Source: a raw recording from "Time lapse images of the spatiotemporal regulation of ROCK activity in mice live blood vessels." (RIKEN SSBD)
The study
Subcutaneous arterioles of living mice were imaged by two-photon microscopy before and after focal laser ablation, a model of vasospasm. Mice carried FRET biosensors for ROCK, ERK or PKA, or a calcium sensor in smooth muscle; some received drugs or PBS.

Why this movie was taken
It is one of several PKA-sensor ablation recordings; no drug is listed. Top: grey, total sensor fluorescence (structure, not activity); blue, second-harmonic signal of collagen or striated muscle (inferred). Bottom: FRET/CFP ratio relative to baseline, blue 0.8 through cyan, green 1.05 and yellow to red 1.3 (higher = more PKA activity); dim where signal is weak, grey where a detector saturated. One optical plane, 145 x 36 µm, 0.284 µm/pixel; 39 frames, 5.01 s apart, 0 to 191 s. Frames 1-10 are baseline; 11-14 are black, with no images. Ablation is inferred in this pause, exact moment unknown; imaging resumes at frame 15 (70 s). The sensor is not specific to smooth muscle. Ratios are uncalibrated, unreliable in burned tissue and flowing blood, and sensitive to focus; motion and focus are uncorrected. Oblique streaks in the lumen are probably moving blood cells.

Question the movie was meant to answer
Do PKA activity and the shape of the vessel change after focal laser ablation, and if so, where and when?

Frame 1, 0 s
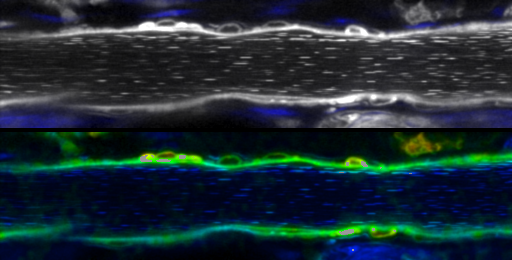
This is a living subcutaneous arteriole cut lengthwise, with blood running through an open lumen about 20 µm wide between two thin walls. The endothelium lines such a vessel and smooth muscle wraps around it. The sensor labels both kinds of cell, and this plane does not separate them cleanly. The rounded cells bulging from the outer face of the wall, with sensor-poor centres that are probably nuclei, may be mural cells cut across or other perivascular cells.

Smooth muscle tone sets the calibre. Calcium and ROCK promote myosin phosphorylation and contraction. PKA, activated by cAMP downstream of signals such as prostacyclin or adenosine, generally opposes them and favours relaxation. The experiment will burn a small spot and ask whether PKA rises or falls, in which cells, and whether the vessel narrows.

For now the vessel is uninjured and perfused: its lumen is wide along the whole segment and filled with streaks, probably moving blood cells. The wall's PKA ratio sits around the baseline, with modest variation along its length. Several bulging cells and a ragged cell outside the vessel read higher, though some of the bulging cells contain saturated pixels. One frame cannot show whether these differences are stable, and the low ratio in the blood says nothing about PKA.

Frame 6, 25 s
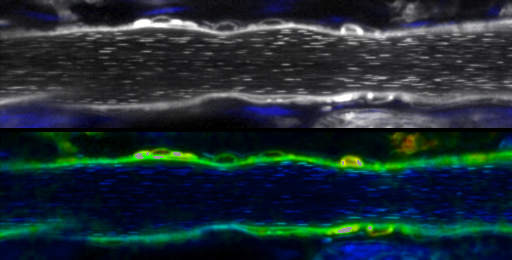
The arteriole holds a steady resting state. Its lumen stays about 20 µm wide with the same gentle undulations along both walls, and blood cells keep passing, since the streaks form a new pattern in every frame. With no visible narrowing or rhythmic diameter change over 25 s, contractile and relaxing drives on the smooth muscle are probably near balance, though half a minute is too short to exclude slow vasomotion.

The PKA pattern is also largely stable, which settles a question left open at the start: the same bulging cells stay above the rest of the wall. They may have higher basal cAMP/PKA signalling, but saturation and baseline scaling could contribute. The upper wall reads slightly higher than at 0 s, by a small amount that tissue drift or focus could explain. The ragged perivascular cell fades in structure as its ratio fluctuates, so it is probably slipping out of the plane and is a poor PKA reporter here.

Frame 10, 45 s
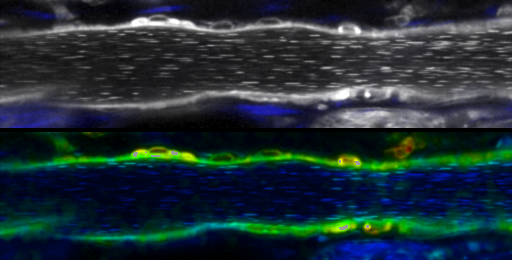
The arteriole stays at rest, and this is the last image before the pause in which ablation is inferred. Blood still flows, as new streaks cross the lumen in every frame, and the wall keeps its undulations without coordinated narrowing. Beside the lower bulging cells, the wall looks broader and hazier on its luminal side. Because the rest of the segment keeps its width, this is more likely a slight focus change, cutting the curved wall more obliquely, than local contraction.

The wall's PKA ratio creeps upward without any spreading wave: by about 4-5% over 45 s along most of the upper wall and 1-3% along the lower, with the same bulging cells still highest. Slow cAMP/PKA activation during imaging could do this, but so could focus or bleaching of one fluorophore. Other recordings in this series creep up by 5-10% before ablation too, so a later rise means something only if it clearly exceeds this drift. The ragged perivascular cell now shows rounded outlines, so my earlier reading that it was simply leaving the plane needs correcting: different parts of it, or of a small cluster, are probably moving through focus. Its high ratio remains hard to interpret.

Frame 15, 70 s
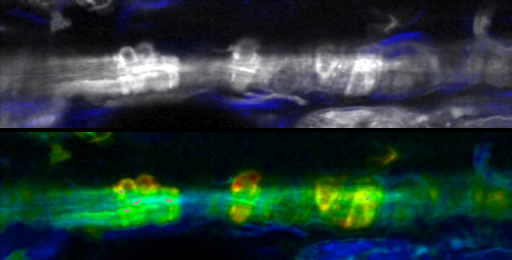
Across the pause, the arteriole has probably constricted strongly: the open lumen and its streaks are gone, and the labelled tube is about 12 µm across, where it spanned more than 20 µm. Formerly flattened bulging cells now stand out as round humps, as expected if the muscle beneath them shortened. However, surrounding collagen and cells have changed too, so a focus shift that grazes the wall contributes. Lost streaks therefore do not prove that flow stopped, and no clear burn marks the ablation site.

The wall now shows lengthwise strands, probably endothelium, perhaps folded, and discrete crosswise bands, probably smooth muscle or other mural cells. Some humps continue into these bands, supporting a mural identity.

PKA ratios are uneven: several humps and bands read well above baseline, while the strands stay near or below it. This could be a mural cAMP/PKA rise opposing constriction, but these may be different cells, or ones already high, so a response is unproven.

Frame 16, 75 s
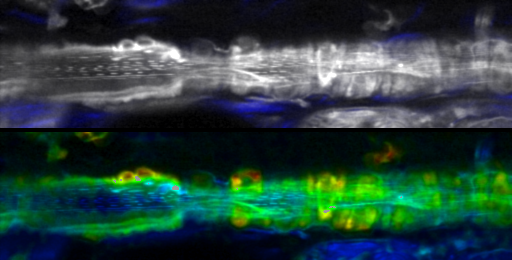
The arteriole is carrying blood through a lumen that is narrower than at baseline. In the left segment the plane again cuts between two separate walls, and fine dashes, probably moving blood cells, fill the space, with more near the middle. Surrounding collagen has changed since 70 s, so the plane has moved and the lumen's apparent loss then was at least partly a grazing cut through the wall. A brief closure that reopened within 5 s cannot be excluded. The gap is now about 10 µm, against roughly 20 µm before the pause, and the whole tube is about 17 µm across, against 24-25 µm. This supports real constriction, though an off-centre plane could exaggerate it. The tube looks wider than 5 s ago, which the focus change explains as well as relaxation would.

The same humps stay high in PKA ratio, and the crosswise bands, probably mural cells, still read above the lengthwise strands. This suggests a difference between cells rather than a new rise.

The left walls converge and end abruptly beside a saturated, low-ratio spot. This may be the injury, but its ratio cannot be trusted. Low values in the newly exposed lumen are blood, not falling PKA.

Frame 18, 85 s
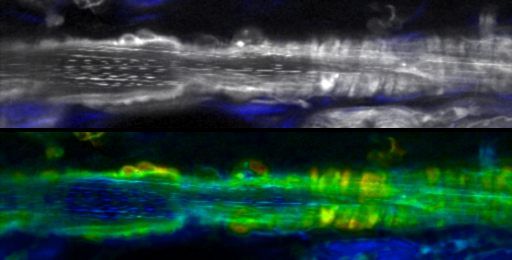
The arteriole is probably starting to reopen. From 75 to 85 s its left lumen widens from about 10-11 to 13 µm and the whole tube from 17 to 19-20 µm, while the collagen around it hardly changes, so easing of the muscle fits better than a focus shift alone. Both remain well short of baseline. Flow also recovers from a stumble: at 80 s the usual dashes thin to about a third in the left lumen, and chevron-shaped bright traces appear with their tips aligned along the vessel, as slow blood moving to and fro would leave. By 85 s dense dashes are back. In another ablation recording of this series, stalled blood restarts with similar slanting traces.

A dark channel carrying streaks now runs on into the middle segment, where it is only about 6 µm wide in this plane. The abrupt end at 75 s was therefore partly the plane leaving the lumen, although the lower wall still steps inward there, possibly marking stronger constriction.

The saturated spot that I considered a possible injury has gone, so it was more likely blood-borne material or something leaving focus; the burn remains unlocated.

The crosswise bands, probably mural cells, flank the channel and keep their higher PKA ratios, with at most a slight rise and no spreading wave. The middle hump's new low-ratio patch surrounds a saturated dot as its outline fades, so it does not show PKA falling.

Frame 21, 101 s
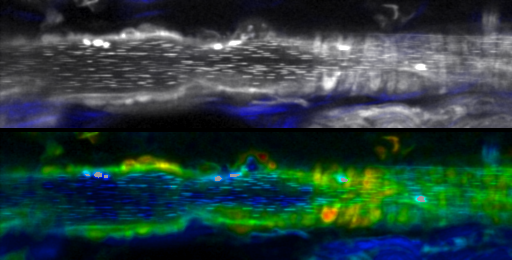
Probably an early haemostatic response: bright, saturated bodies collect along the luminal side of the upper wall at 90 s, build into a larger clump beneath the middle hump by 96 s, and are mostly gone by 101 s, leaving a few scattered along the vessel. Sensor-bearing platelets sticking to damaged endothelium and then breaking away would explain this rapid build-up and loss, although leukocytes or debris are possible. The low-ratio pocket under that hump persists, making this stretch of wall a candidate injury site, but its ratio is not a PKA readout.

Blood keeps flowing and the vessel goes on widening. Since 85 s the left tube has grown from 19-20 to 20-22 µm and its lumen from 13 to about 14 µm, mainly because the upper wall moves outward while the collagen beside it barely changes. Dashes fill the middle lumen across roughly 10 µm instead of 6, where recovery and a more central plane may both contribute. Other ablation recordings in this series also narrow and then partly or largely re-widen.

Mural bands remain high in PKA ratio. One lower cell climbs further by 101 s, possibly a local PKA rise, without a spreading wave.

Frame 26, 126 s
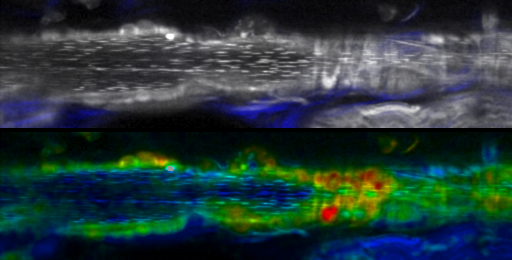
A cluster of wall cells is probably raising its PKA activity. Among the crosswise bands downstream or upstream of the middle hump, the ratio climbs plainly from 106 s, first in individual upper spots, and by 121-126 s covers a patch about 20-25 µm long. The lower cell flagged at 101 s climbs too, now near the top of the scale. These cells keep their positions and shapes, so focus drift alone is an unlikely cause; this goes beyond the fixed cell differences I favoured at 75 s, and beyond the slow creep before ablation. The lower cell wraps crosswise like a mural cell, but the upper hot areas run lengthwise across several bands, so endothelium may respond as well. Wall beyond the patch shows no comparable rise, which argues for a local signal, perhaps prostacyclin or adenosine raising cAMP, rather than a vessel-wide wave.

The clump beneath the middle hump re-forms, larger in extent along the wall, at 106 s and is gone by 116 s, strengthening the case for recurrent platelet adhesion at damaged wall nearby.

Blood keeps flowing through a left lumen of about 14 µm. The widening levels off near 111 s, so most of it came before this broad PKA rise, and PKA cannot simply be credited with the recovery.

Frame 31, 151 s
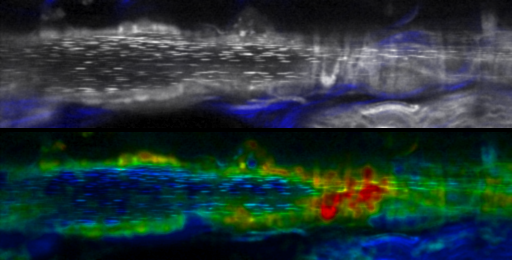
The PKA-high patch is strengthening without spreading much. Its crosswise bands and the U-shaped lower cell climb to the top of the ratio scale by about 136 s and stay there, although a few upper bands nearest the open lumen ease back. Any further rise would be hidden by the scale. The hottest zone now also fills gaps between bands, so it cannot be assigned to mural cells alone. In other recordings of this series the rise after ablation mainly follows the luminal lining, probably endothelium. Just beyond the patch, a rounded, collagen-edged body now fills much of the plane, so that boundary may partly be the plane leaving the wall. Farther along, the wall stays only slightly above baseline, which still favours a local response. cAMP probably remains high through a local mediator or injury nearby.

The vessel does not visibly widen further: blood keeps flowing through a left lumen still about 14-15 µm wide.

Saturated bodies, possibly platelets, gather along the upper wall beside the left humps at 131-136 s, with one larger body just past the middle hump at 131 s. They give way to a slanting streak into the lumen at 141 s, as if material were being pulled off by flow, and are gone by 146 s. This scatter weakens my case for a single injury site beneath the middle hump.

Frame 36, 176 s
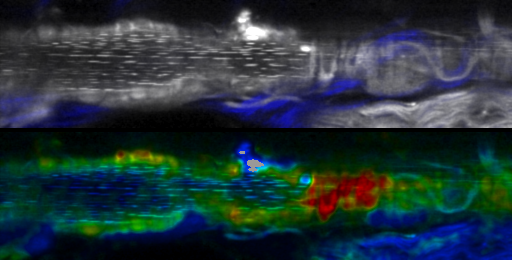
Platelets are probably plugging a breach in the wall at the middle hump. Sensor-bright material appears at the hump's base at 166 s. By 171-176 s it forms a saturated mass extending outward through the hump, beyond the wall line, whereas earlier clumps stayed on the luminal side. Nearby wall keeps its form, so growth or leakage into a wound explains this better than focus drift, though leukocytes or debris remain possible. This restores the middle hump as the leading injury candidate, which I had downgraded at 151 s.

The PKA-high patch, roughly 15-20 µm along the vessel from the plug, keeps its high ratio and fills in as upper bands climb again, without lengthening much. The wall between them also rises by 161-166 s; its later low ratio coincides with bright material, so it does not show PKA falling.

Blood still flows through a left lumen near 14-15 µm wide: plugging has not blocked the vessel, and the sustained PKA signal brings no further visible widening.

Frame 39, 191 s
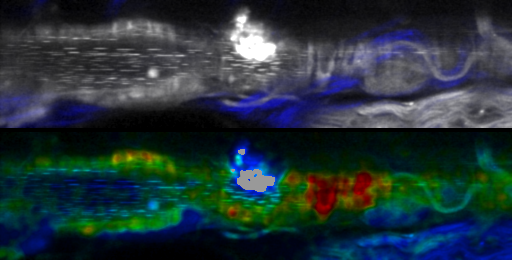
The plug is growing into the lumen. The saturated mass, probably aggregating platelets, stays anchored through the middle hump while its inner face advances between 176 and 186 s, then slows. It is now roughly 12 µm wide and reaches about halfway across the lumen in this plane. Its persistence, unlike the earlier clumps that vanished, favours firm adhesion at a wound, with captured platelets recruiting more.

Blood still passes beneath the plug. Beyond it, toward the PKA-high patch, streaks become sparse and hazy wall fills the view from 186 s, through reduced flow, local narrowing or a more grazing plane. A round body in the left lumen at 191 s may be a leukocyte.

The patch keeps its high PKA ratio, though a gap opens between its hottest bands; the plug's ratio is unreadable. The movie ends supporting a gradual, local PKA rise in the wall, and a narrowing across the pause that probably recovered in part by about 111 s and then stopped short of baseline.

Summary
Smooth muscle tone sets an arteriole's calibre: calcium and ROCK favour contraction, while cAMP/PKA generally favours relaxation. From 0 to 45 s the vessel rested, perfused through a lumen about 20 µm wide, with a few bulging cells higher in PKA ratio and the upper wall creeping up by 4-5%. After the pause in which ablation is inferred, it had probably constricted. The closed appearance at 70 s was at least partly a grazing cut; by 75 s blood was passing through a left lumen of about 10-11 µm. Flow faltered at 80 s and returned by 85 s. The vessel then probably re-widened, to a lumen of 14-15 µm by about 111 s, and stopped there.

One lower cell's PKA ratio climbed gradually from about 75-80 s. From 101-106 s a patch of wall among crosswise bands followed, reaching the top of the scale in places by 136 s and staying high to 191 s. Meanwhile bright bodies, probably platelets, repeatedly gathered and disappeared along the upper wall. From 166 s they built a lasting plug at the middle hump, which reached about halfway across the lumen while blood still passed beneath it.

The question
Partly. PKA activity probably rises, gradually and locally: compare 0, 85, 151 and 191 s. The rise is confined to a patch about 15-25 µm long, to one side of the plug, and no sustained vessel-wide wave appears. It far exceeds the creep before ablation. Scale saturation hides its peak, a collagen-edged body obscures its far boundary, and ratios in the plug and blood are unreadable.

The vessel probably narrows and partly recovers: its left lumen is about 20 µm at 0 s, 10-11 µm at 75 s, 13 µm at 85 s and 14-15 µm from 111 s. The tube grows from 17 to 21-23 µm between 75 and 111 s while nearby collagen changes little, so focus alone does not explain it. Most widening preceded the broad PKA rise, so PKA is not shown to cause it. The missing ablation frames, unconfirmed burn site and lack of an unablated control prevent firm claims about onset or cause.

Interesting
1. The responding cells may be endothelial as well as mural. The U-shaped lower cell looks mural, but the patch also fills gaps between bands, and in three other ablation recordings the rise mainly follows the luminal lining while outer bulges stay lower. Bulging cells in roughly this region already read high at 0 s, so some could be primed. Confidence is low because tissue moved. Endothelial and mural markers with three-dimensional tracking would test it.

2. The PKA response is lopsided: left humps, only somewhat farther from the plug, show no comparable climb. Flow could carry a mediator such as prostacyclin or adenosine downstream, or cells could differ in receptors. Confidence is moderate in the asymmetry, low in the cause. Measuring flow direction, moving the burn, and blocking COX or adenosine receptors would help.

3. Clumps come and go before one persists, as if adhesion must outcompete flow. Thrombi are known to pass through repeated growth and resolution, with PKA acting as a brake in platelets [PMC7383902]. Delayed wall failure is an alternative. Platelet identity is likely but unproven. Labelled anti-GPIbβ antibody and plasma dextran would identify platelets and reveal leakage; platelet depletion would test whether the plug influences the PKA patch.

